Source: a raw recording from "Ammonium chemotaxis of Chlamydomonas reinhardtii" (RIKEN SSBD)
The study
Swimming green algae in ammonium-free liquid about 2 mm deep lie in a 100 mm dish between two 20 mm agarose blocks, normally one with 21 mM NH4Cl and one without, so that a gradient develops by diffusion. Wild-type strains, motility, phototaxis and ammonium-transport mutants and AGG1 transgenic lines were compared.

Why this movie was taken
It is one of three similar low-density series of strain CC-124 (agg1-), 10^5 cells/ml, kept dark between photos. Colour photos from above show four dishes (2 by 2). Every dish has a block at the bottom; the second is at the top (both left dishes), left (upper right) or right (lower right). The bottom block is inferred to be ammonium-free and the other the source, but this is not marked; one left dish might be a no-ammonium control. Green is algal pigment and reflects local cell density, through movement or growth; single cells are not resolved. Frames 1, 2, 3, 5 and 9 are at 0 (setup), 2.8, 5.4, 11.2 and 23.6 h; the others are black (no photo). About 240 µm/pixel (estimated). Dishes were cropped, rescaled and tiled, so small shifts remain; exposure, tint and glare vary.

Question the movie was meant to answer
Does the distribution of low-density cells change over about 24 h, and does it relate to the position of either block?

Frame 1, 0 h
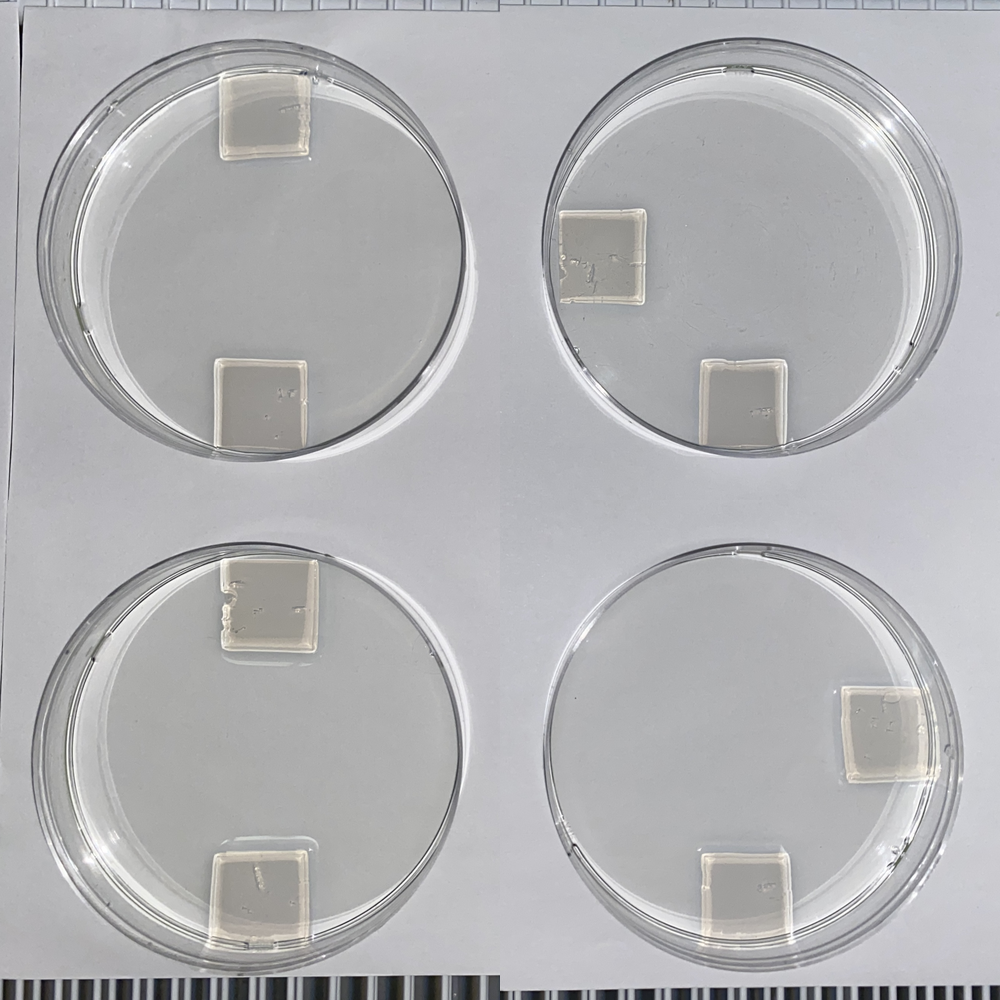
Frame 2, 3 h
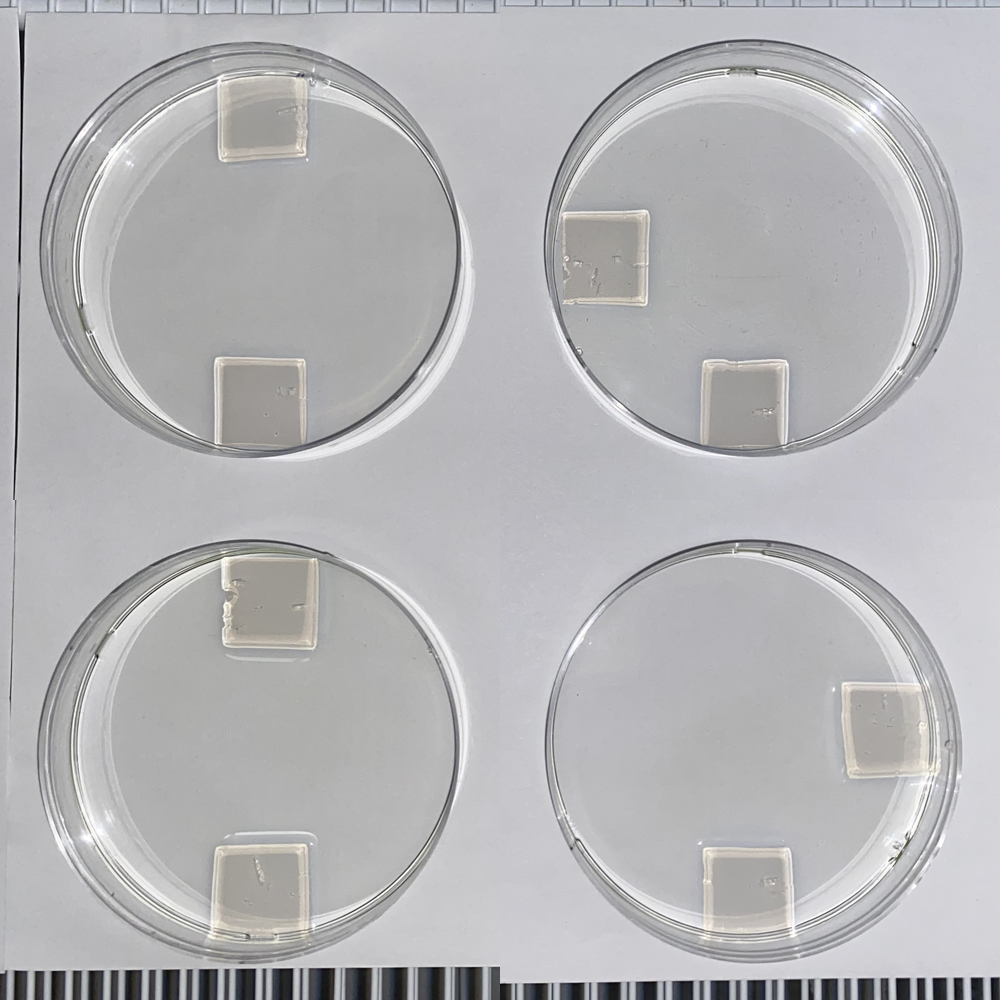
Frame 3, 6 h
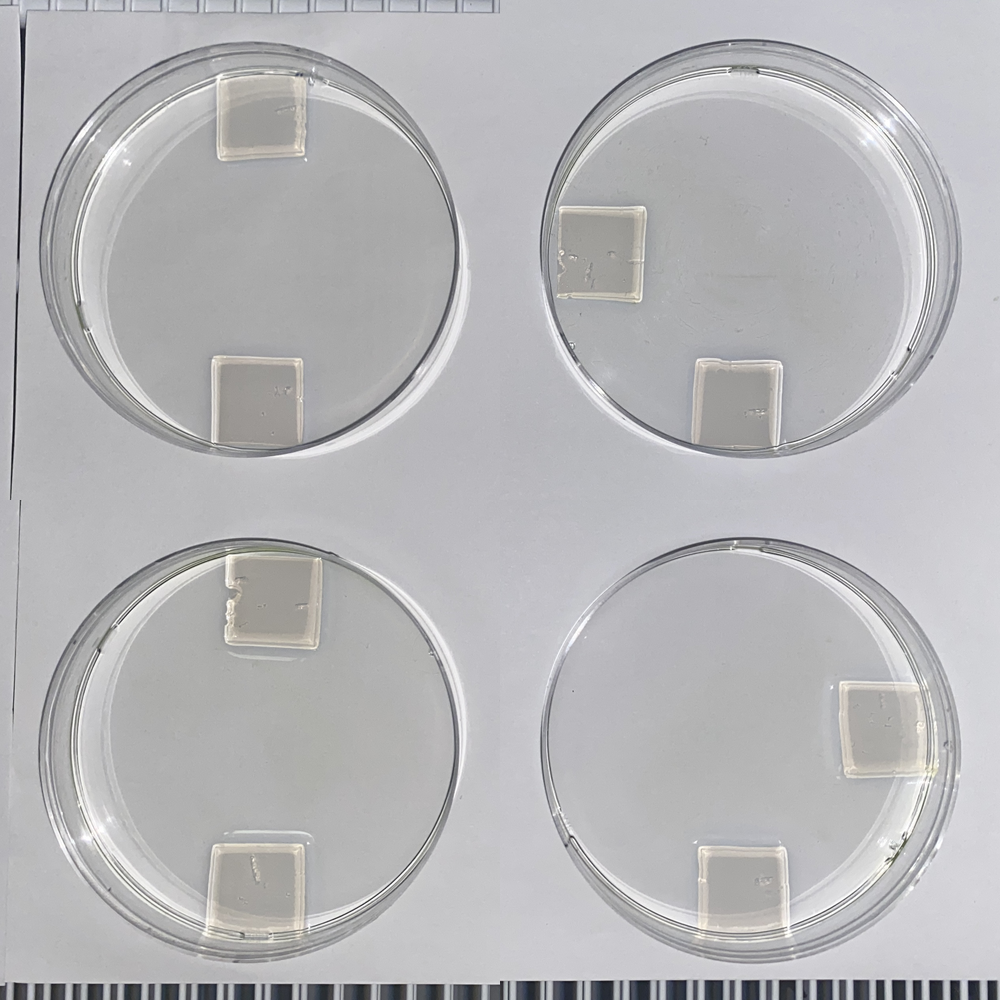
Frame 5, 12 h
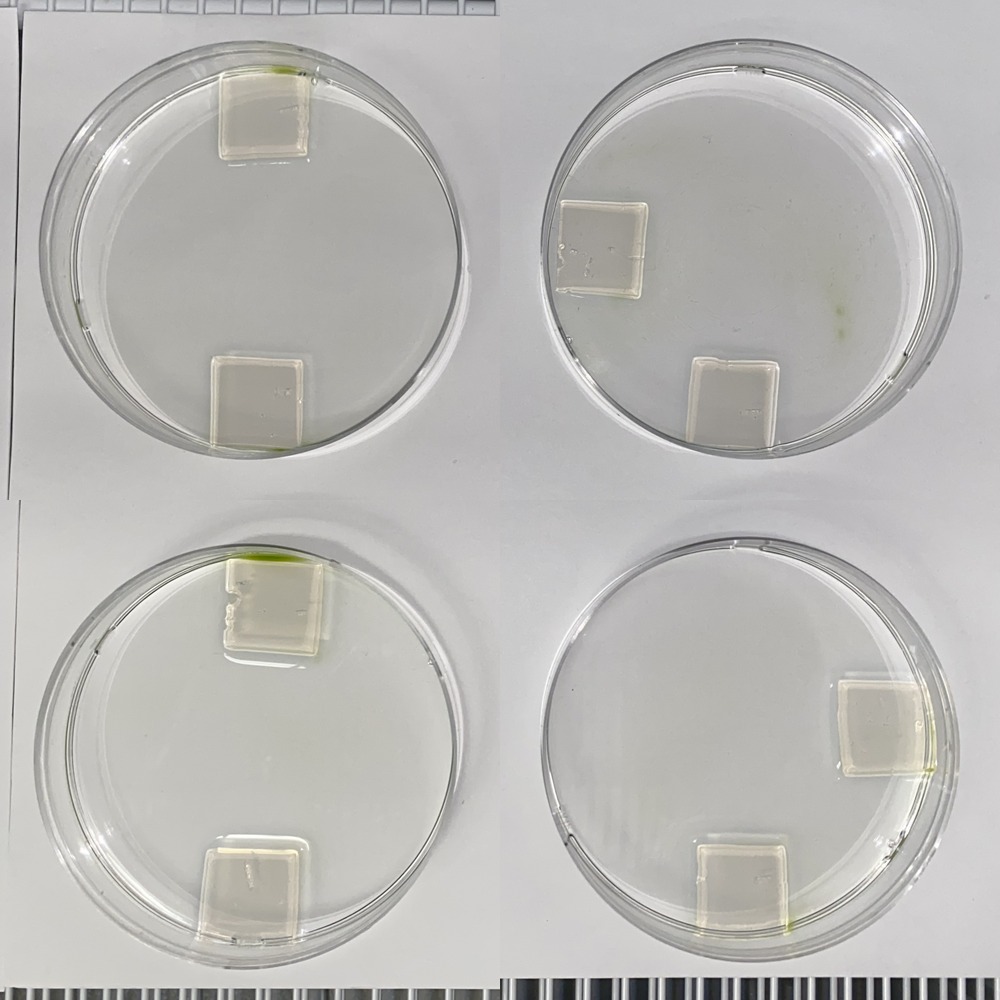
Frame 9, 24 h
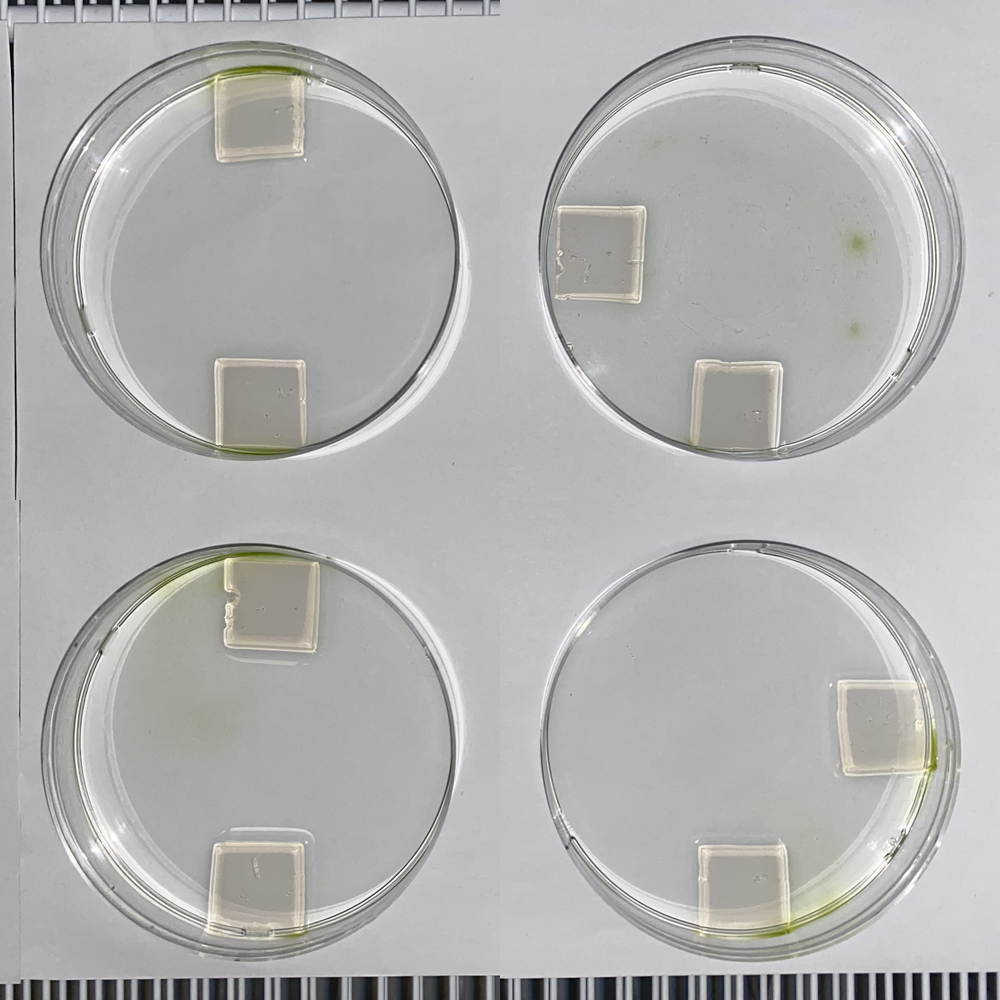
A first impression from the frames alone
Cells form compact patches in open liquid far from any surface, and the spacing changes from about 5 mm to about 2 cm. Frames: faint pigment at 3-6 h sharpens by 12 h into a smear with two spots about 5 mm apart. By 24 h there are two compact patches about 2 cm apart, roughly 5 cm from the side block. The lower patch stays near its earlier place, so either the other moved about 1.5 cm or a new one formed. Knowledge: swimmers at about 100 µm/s would cover that distance in minutes if heading straight, and an unattached patch should disperse unless something maintains it. Inference: a collective structure such as a bioconvection plume may drift or split slowly, or settled clumps may have formed or been moved by handling. No other dish in this series makes such compact patches away from walls.

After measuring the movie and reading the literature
Dark-kept algae gathered into two open-water spots
In one of twelve dishes kept in the dark, algae gathered into two green spots a few millimetres wide in open liquid rather than at the presumed ammonium block; the spots were 5 mm apart at 11 h and 2 cm apart at 24 h, and the photos cannot show whether a spot moved or a new one formed, or what held them together.

The tests that would show a mechanism, namely time-lapse, flow, depth and cell motility, cannot be run on five photos. What follows is a real pattern in 1 of 12 dishes with an untested cause.

Algae kept in the dark in a shallow dish were expected to drift towards the block presumed to hold ammonium. In one dish nothing compact is visible up to 5.4 h; at 11.2 h a faint smear contains two green spots; at 23.6 h there are two stronger ones. They are pigment, several times stronger than any earlier excess there. With the scratches on the dish floor as landmarks, they are 5.2 mm apart at 11 h and 20.3 mm apart at 24 h. The lower spot at 24 h lies 2.2-2.5 mm from an earlier one, the upper 15.7 mm from either, with registration errors far smaller. A weak arc joins the upper spot to a faint third focus.

The other 11 dishes have no such spot, and planted spots of the 12 h strength were always found in them, though very faint ones were not. One neighbouring dish has a broad diffuse cloud in open liquid at 24 h.

Two photos 12 h apart cannot tell a travelling patch from one that dissolved while another condensed. Pigment in the pair rises 1.7-fold in equal apertures, no more than one cell doubling might give, so late recruitment is not shown. The dish was also turned by a few degrees between photos, and stirring of settled cells during handling remains possible.

Two dishes with the same block layout, in the other movies, collect cells at the left block; this one does not. A weak or faulty block cannot be excluded. The bottom block, presumed free of ammonium, has more pigment beside it than the left one.

The source paper (PMC10319813) describes lit CC-124 cells at this density collecting in open liquid at the dish centre and then moving to the source, and aggregates pushed by swimmers. For the dark series it says clear collective migration was not visible. This dish is best read as an exceptional dark case of gathering, off centre and without arrival. Adhesion, a sinking plume and settled cells gathered by handling stay open. Published plumes of this alga in thin layers used about 800 times more cells, although local density inside a patch is far higher.

Verdict: the observation is real, unrepeated, and close to the authors' own theme. Splitting or migration is not supported over new formation. Infrared imaging at minute intervals with a focus scan would decide.

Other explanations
1. Within the best description, bioconvection plume (about 30%) versus adhesion-based clumping (about 30%). For a plume: width of one to two depths, core plus halo, positions that change; free swimmers would spread from such a patch within about a minute (recalled diffusivity about 0.07 mm2/s, inference). Against: 10^5 cells/ml is about 800 times below the 8x10^7 at which plumes were shown in C. reinhardtii layers up to 1 mm, no regular array, flow unmeasured. For adhesion: aggregates reported in this strain. Against: reported in light.
2. Settled or flocculated cells moved and gathered by handling, about 30%. For: the dish is turned 3.5 and 1.7 deg between photos; the lid was removed for photos; the lower-left dish in the same series has a diffuse cloud and rim streak after a strong 12 h band at its top block, which could be resuspension. Against: similar handling left no compact patch in 11 dishes; off-centre position.
3. Local growth of attached colonies, about 5%. For: the pigment rise fits one doubling. Against: all 24 h positions differ from the 12 h ones by at least 2.2 mm, far beyond the registration error.
4. Marks, glare, shadow or processing, under 2%: see tried and rejected.
5. A faulty, missing or mislabelled ammonium block, or a light leak, may explain where the cells are; not testable. It can combine with 1-3.

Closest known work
Nearest: PMC10319813 (opened). Same strain, density and dish design; reports CC-124 collecting in open liquid in light and then moving to the source, and aggregates under the microscope. Left as new: compact off-centre patches in the dark, in 1 of 12 dishes, without arrival at the presumed source.
PMC11789023 (opened, passages): C. reinhardtii millimetre-scale plumes at low light and low oxygen in thin sealed layers; about 800 times more cells, regular pattern.
PMC12806025 (opened, passages): B. subtilis plumes migrate, merge and are born; other organism, far denser.
PMC11621555 (opened, word search only): later ammonium chemotaxis paper; nothing on patches found.
PMC4823988 (opening of abstract in search only): patches of Chlamydomonas through taxes; bubble plume.

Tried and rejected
Floor marks and registration error: rejected by scratch-based registration with two transform models and bootstrap. Shadow doubling of one patch: rejected because separation goes from 5 to 20 mm. Averaging or projection: the frames are single photos, so neither applies; cropping, rescaling and tiling can shift and turn a dish, but the registration corrects this and they cannot add two green spots or separate them by 15 mm. Excerpting matters: only five photos exist, none between 11.2 and 23.6 h, so the appearance of a split or migration could come from sampling alone.
Detector: no compact patch in the other 11 dishes; the strongest other hits (up to 3.7) sit at block edges, LL of other3 checked by eye, LR judged from position.
My earlier claim that a 3-fold pigment rise implies recruitment is withdrawn: equal apertures give 1.7-fold. A whole-dish pigment budget was not used: tint and illumination differ and its patch apertures differed.
Failed script: a check. Lit low-density movie not available. Searches without a direct match: checks.

